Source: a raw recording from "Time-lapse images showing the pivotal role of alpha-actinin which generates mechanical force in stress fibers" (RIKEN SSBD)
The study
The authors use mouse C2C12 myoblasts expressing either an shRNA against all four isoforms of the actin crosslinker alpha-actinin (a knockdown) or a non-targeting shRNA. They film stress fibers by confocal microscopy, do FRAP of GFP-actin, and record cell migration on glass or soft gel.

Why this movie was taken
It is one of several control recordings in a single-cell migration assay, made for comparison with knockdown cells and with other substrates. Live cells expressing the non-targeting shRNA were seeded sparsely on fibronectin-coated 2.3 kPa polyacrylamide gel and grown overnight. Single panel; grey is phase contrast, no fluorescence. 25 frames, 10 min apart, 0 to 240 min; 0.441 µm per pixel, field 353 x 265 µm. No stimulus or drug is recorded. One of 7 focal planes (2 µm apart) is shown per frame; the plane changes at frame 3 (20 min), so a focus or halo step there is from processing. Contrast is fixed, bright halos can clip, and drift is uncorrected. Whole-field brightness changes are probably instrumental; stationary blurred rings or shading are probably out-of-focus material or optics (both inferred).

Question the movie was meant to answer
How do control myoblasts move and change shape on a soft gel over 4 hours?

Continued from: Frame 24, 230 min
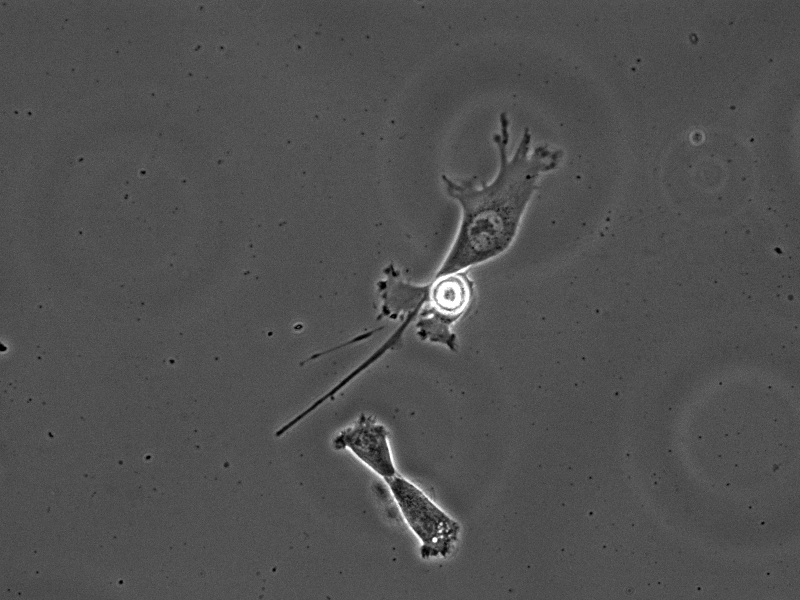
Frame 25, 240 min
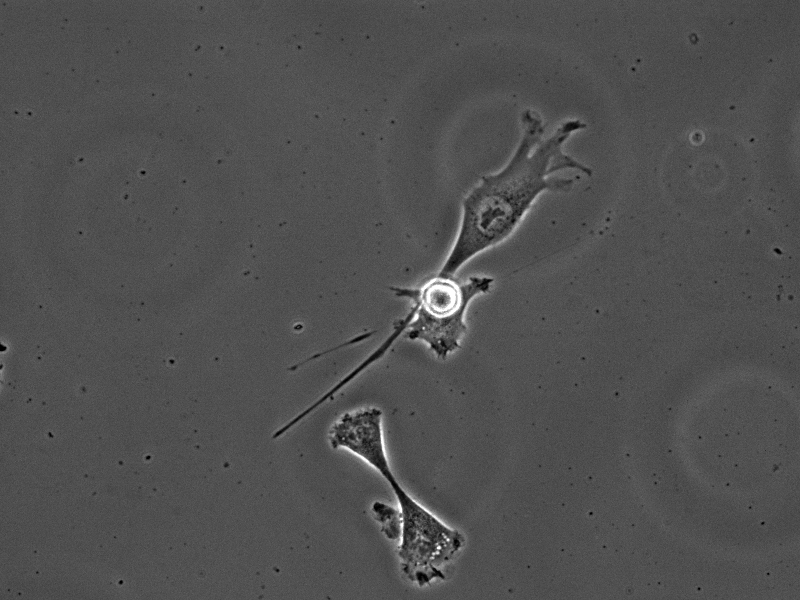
The lower neighbour's daughters keep crawling apart, stretching their link: the short neck becomes a smooth, tapered strand roughly 15 µm long. The lower daughter's ruffled end advances about 13 µm, its sister's about 5 µm, yet the strand holds, so abscission is probably still pending. The lower daughter also appears to open a small flank lamella where the faint patch lay, although that patch could include debris.

The solitary cell's inner daughter probably respreads beneath its sister: the fan there widens, and a new arm emerges opposite the tail-side fan, which collapses to a frayed spike. The sphere moves only about 5 µm, consistent with towing that stops once its carrier spreads. It remains round about 50 min after cleavage. The isolated strand shifts 3-5 µm away from the cells, so it is probably untethered, perhaps a motile fragment.

The upper cell drops its side and beaded arms for a forked front, and its nucleus gains about 8 µm while its rear tip holds. To the end, fronts turn over faster than rears release.

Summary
Control myoblasts crawl by pushing out actin-rich lamellipodia, anchoring them to fibronectin and pulling the body forward, probably with myosin II. In this movie they built and lost fronts within 10-20 min, while rears often held for an hour or more. From 0 to 120 min the solitary cell tried apical, flank and foot protrusions, and its nucleus moved about 40 µm net from a long-anchored tail. The upper cell shed its first rear by 30 min, then travelled along the solitary cell's tail until about 130 min. Its nucleus ended about 140 µm from its start, with a new rear whose tip stayed within about 2 µm from 160 min on.

Division interrupted crawling. In three cells the nucleoli faded in the last frame before rounding. The third cell rounded by 110-120 min and probably divided by 140 min. The lower neighbour rounded by 160 min and cleaved by 180 min; the solitary cell followed at 170 and 190 min. The lower neighbour's daughters respread and by 240 min crawled apart on a thin strand, while one of the solitary cell's daughters was still round.

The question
Control myoblasts on this soft gel stay elongated and change shape constantly, but their net travel varies widely. The upper cell, the only one in interphase throughout, averaged about 35 µm/h net over 240 min despite splitting and swapping fronts. The solitary cell averaged about 20 µm/h to 120 min, and the lower neighbour's nucleus finished only about 12 µm from its start by then. Spindle, branched and triangular forms interchange, and long tails lag behind.

The movie answers partly. Shape change is clear, but only four cell bodies lie in view, contacts guide or tether some, and three rounded. Without comparison with knockdown cells or glass, it cannot show what depends on alpha-actinin or stiffness.

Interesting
1. Three of four cells rounded within about an hour (110-170 min). In two overlapping fields of another control recording on this gel, three cells also contracted by about 90 min and then divided, while a third control field showed no division in the frames sampled. Shared handling before filming, shared ancestry or chance could explain this. Division is near certain for two cells here and probable for the third; the clustering is weak evidence. Test with a cell-cycle reporter and lineage tracking over many fields.

2. One solitary-cell daughter stayed spherical yet moved about 75 µm from 210 to 240 min, while its sister contracted and respread beneath it. It was still round 50 min after cleavage, whereas daughters in the other control fields had flattened within about 30 min. The sister may tow it through a midbody bridge or simple adhesion, so uneven readhesion could displace daughters. The movement is clear; the mechanism is moderately likely. Test by imaging membrane and midbody markers, then cutting any bridge with a laser.

3. The isolated strand, probably the solitary cell's snapped tail, lasted from 200 to 240 min and shifted several µm away from the cells. It may be a cytoplasmic fragment with its own actin and adhesions, or it may be relaxing passively. Its origin is likely, its motility uncertain. Test with labelled actin, paxillin and membrane, with and without actin inhibition.

